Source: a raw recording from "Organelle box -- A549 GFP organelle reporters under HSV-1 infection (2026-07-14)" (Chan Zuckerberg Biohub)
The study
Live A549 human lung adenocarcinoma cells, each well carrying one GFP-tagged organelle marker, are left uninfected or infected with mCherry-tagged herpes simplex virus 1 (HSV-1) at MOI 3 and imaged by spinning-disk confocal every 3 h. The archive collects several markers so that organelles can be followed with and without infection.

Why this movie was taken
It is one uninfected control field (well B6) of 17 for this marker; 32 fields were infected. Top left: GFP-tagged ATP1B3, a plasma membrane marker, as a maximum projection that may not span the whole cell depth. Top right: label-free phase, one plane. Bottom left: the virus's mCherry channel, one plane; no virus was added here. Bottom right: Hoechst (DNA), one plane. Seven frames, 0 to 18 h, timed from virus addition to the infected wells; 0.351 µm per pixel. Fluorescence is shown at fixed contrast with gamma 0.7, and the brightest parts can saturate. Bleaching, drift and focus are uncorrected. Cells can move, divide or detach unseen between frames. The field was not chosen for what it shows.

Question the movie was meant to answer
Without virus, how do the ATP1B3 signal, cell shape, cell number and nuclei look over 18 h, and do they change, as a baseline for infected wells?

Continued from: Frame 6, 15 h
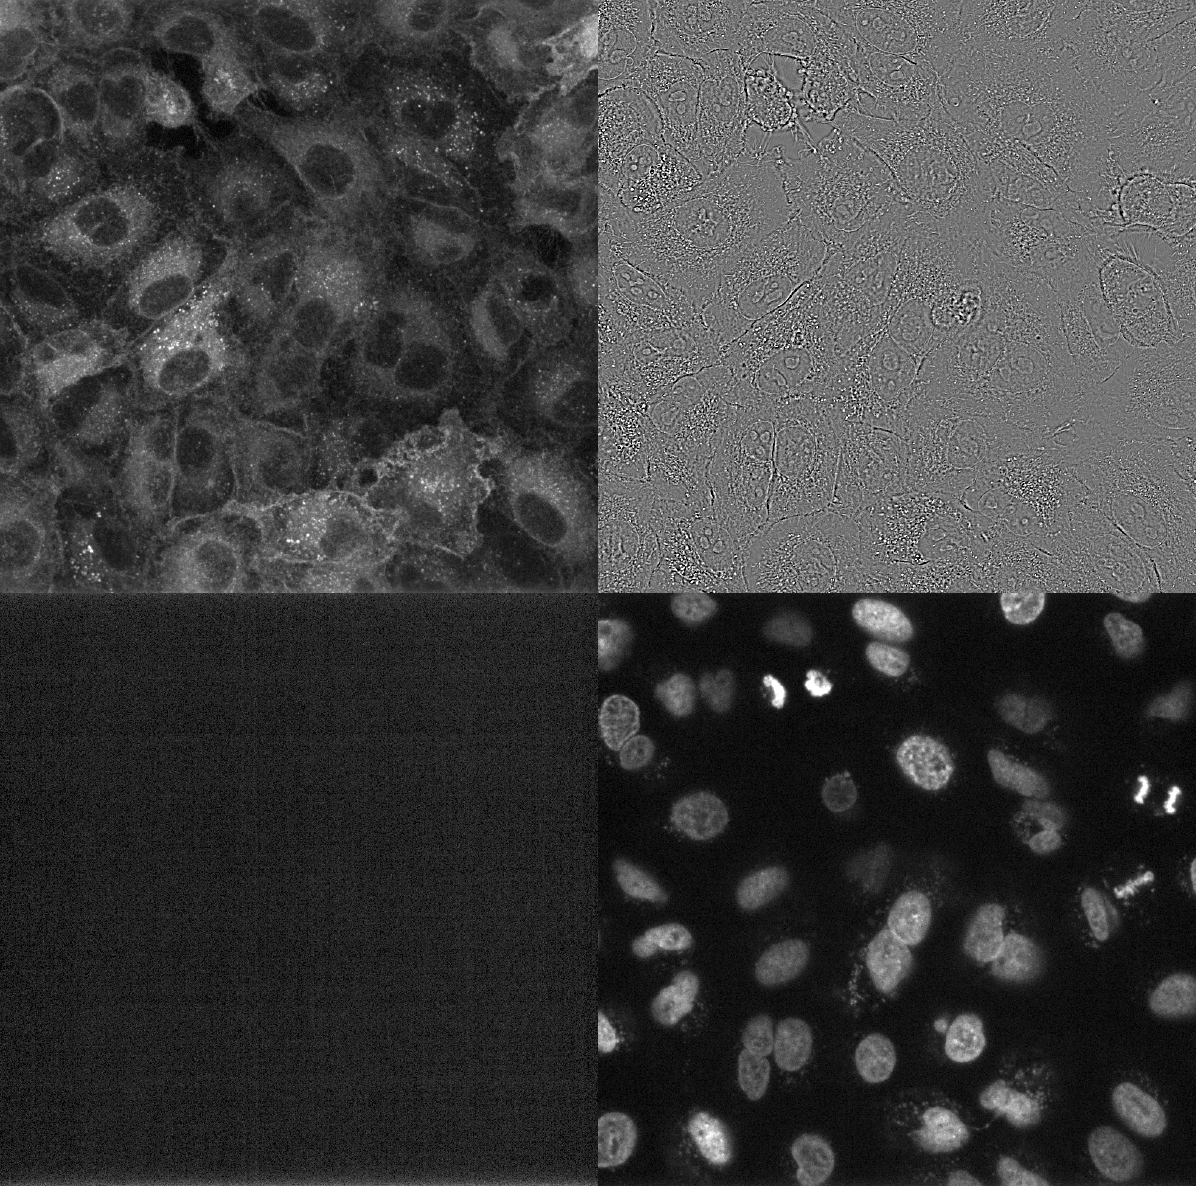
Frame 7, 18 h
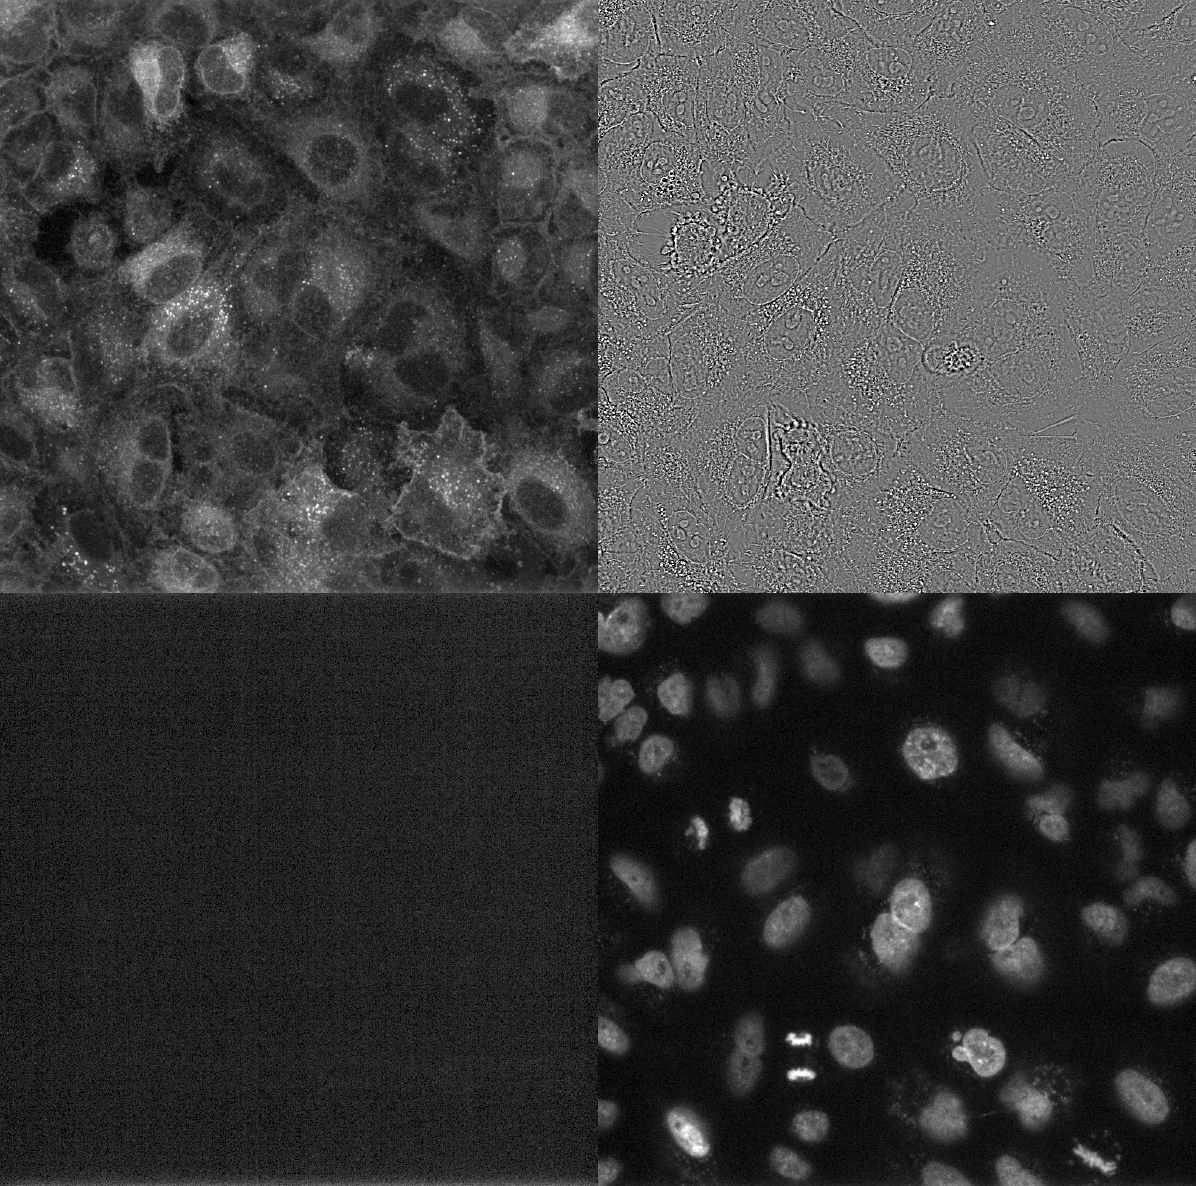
The three divisions caught at 15 h have gone to completion, and three new ones have begun, so the uninfected population is still cycling at 18 h. The upper-left ATP1B3-bright daughters have respread and closed their gap, with interphase nuclei beside concentrated perinuclear signal. Four irregular interphase nuclei near the right edge fit daughters of the earlier anaphase and metaphase cells.

On the left, the cell around a round nucleus has divided into two compact bodies with condensed chromatin, probably telophase, beside a reopened gap crossed by fibres. Lower down, one of three clustered nuclei has become two parallel anaphase bars while the other two stayed in interphase, so it probably belonged to a separate cell. A metaphase plate lies at lower right. Near the bottom, two small nuclei replace one, suggesting a division missed between frames.

The central paired nuclei persist. The budded nucleus now has two small attachments, probably buds or micronuclei. The large, coarse-textured nucleus remains in interphase, weakening the prophase idea. ATP1B3 keeps its border, perinuclear and punctate pools, but its mean signal over cells is about a quarter lower than at 0 h, most of that lost by 6 h. mCherry stays at background.

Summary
These uninfected A549 cells form a migrating, dividing epithelial sheet. ATP1B3, the Na,K-ATPase β3 subunit, marks their borders, ruffles and retraction fibres, plus a perinuclear and punctate pool that is probably protein in transit or in endosomes and lysosomes. Spreading and migration cut bare area from about 11% of the field at 0 h to 2% at 6 h and 0.1% at 12 h; mitotic rounding then reopened about 1%.

Division ran throughout. A metaphase cell and a late-dividing pair at 0 h were followed by single mitotic cells at 3 h (probable), 6 h and 9 h, none at 12 h, and three each at 15 and 18 h. Mitotic cells rounded, opening local gaps that respreading cells, probably including daughters, then closed. The brightest ATP1B3 cell probably divided between 3 and 6 h, and its strong signal passed to two neighbouring cells. Long processes extended and withdrew within hours. mCherry stayed at background.

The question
Largely answered for appearance, partly for ATP1B3 level. Without virus, cells stayed attached and spread apart from mitotic rounding, with no widespread loss. Visible nuclei rose from roughly 40 to 60, though migration across field edges and the single Hoechst plane make this approximate. Nuclei stayed mostly oval, but lobed, paired and budded ones occurred without infection.

ATP1B3 kept its border, perinuclear and punctate pools, but mean signal over cells fell by about 27%, mostly by 6 h, and more from regions away from nuclei than around them. Three other uninfected fields, one in this well and two in well A6, also closed most of their gaps, gained nuclei and lost about 20–30% of the signal, so a fall of this size in an infected well is not by itself a virus effect. Crowding or trafficking could explain it, as could focus, projection depth or bleaching, so membrane level is not settled. Four fields from two wells give only a rough range among controls.

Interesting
1. *Possible chromatin bridge.* The brightest cell's presumed daughters had lobed nuclei at 9 h, with chromatin drawn out between them. A faint Hoechst thread joins them at 12, 15 and 18 h, while the nuclei moved from about 18 to 30 µm apart. Missegregation deforming both nuclei would fit, and the thread's persistence makes a chance overlap less likely. Confidence is moderate. Lamin or BAF staining, z-stacks and H2B imaging every few minutes would test it.

2. *Long-lived nuclear pairs.* Two central pairs stayed in contact from 0 to 18 h while other cells divided. They may be binucleate cells cycling slowly or arrested after failed cytokinesis. Persistence is fairly certain, but shared cytoplasm is not: a thin ATP1B3 line lies between one pair's nuclei at 12 and 18 h, which could be a cell border or pressed nuclear envelopes. The lower-left cell in mitosis at 6 h also probably left two nuclei that touched from 9 to 18 h, so a recent division can look the same. Membrane z-stacks, a FUCCI reporter and p21 staining would help.

3. *Nuclear budding.* One nucleus, probably the same throughout, was folded at 0 and 3 h, had a small Hoechst body beside it at 6 h, a clear bud at 9 h and two small attachments at 18 h. An earlier abnormal mitosis, before imaging, or interphase budding could produce this. The bodies are fairly clear, their origin is not. Faster H2B imaging, with lamin B1, cGAS and γH2AX staining, would separate these.

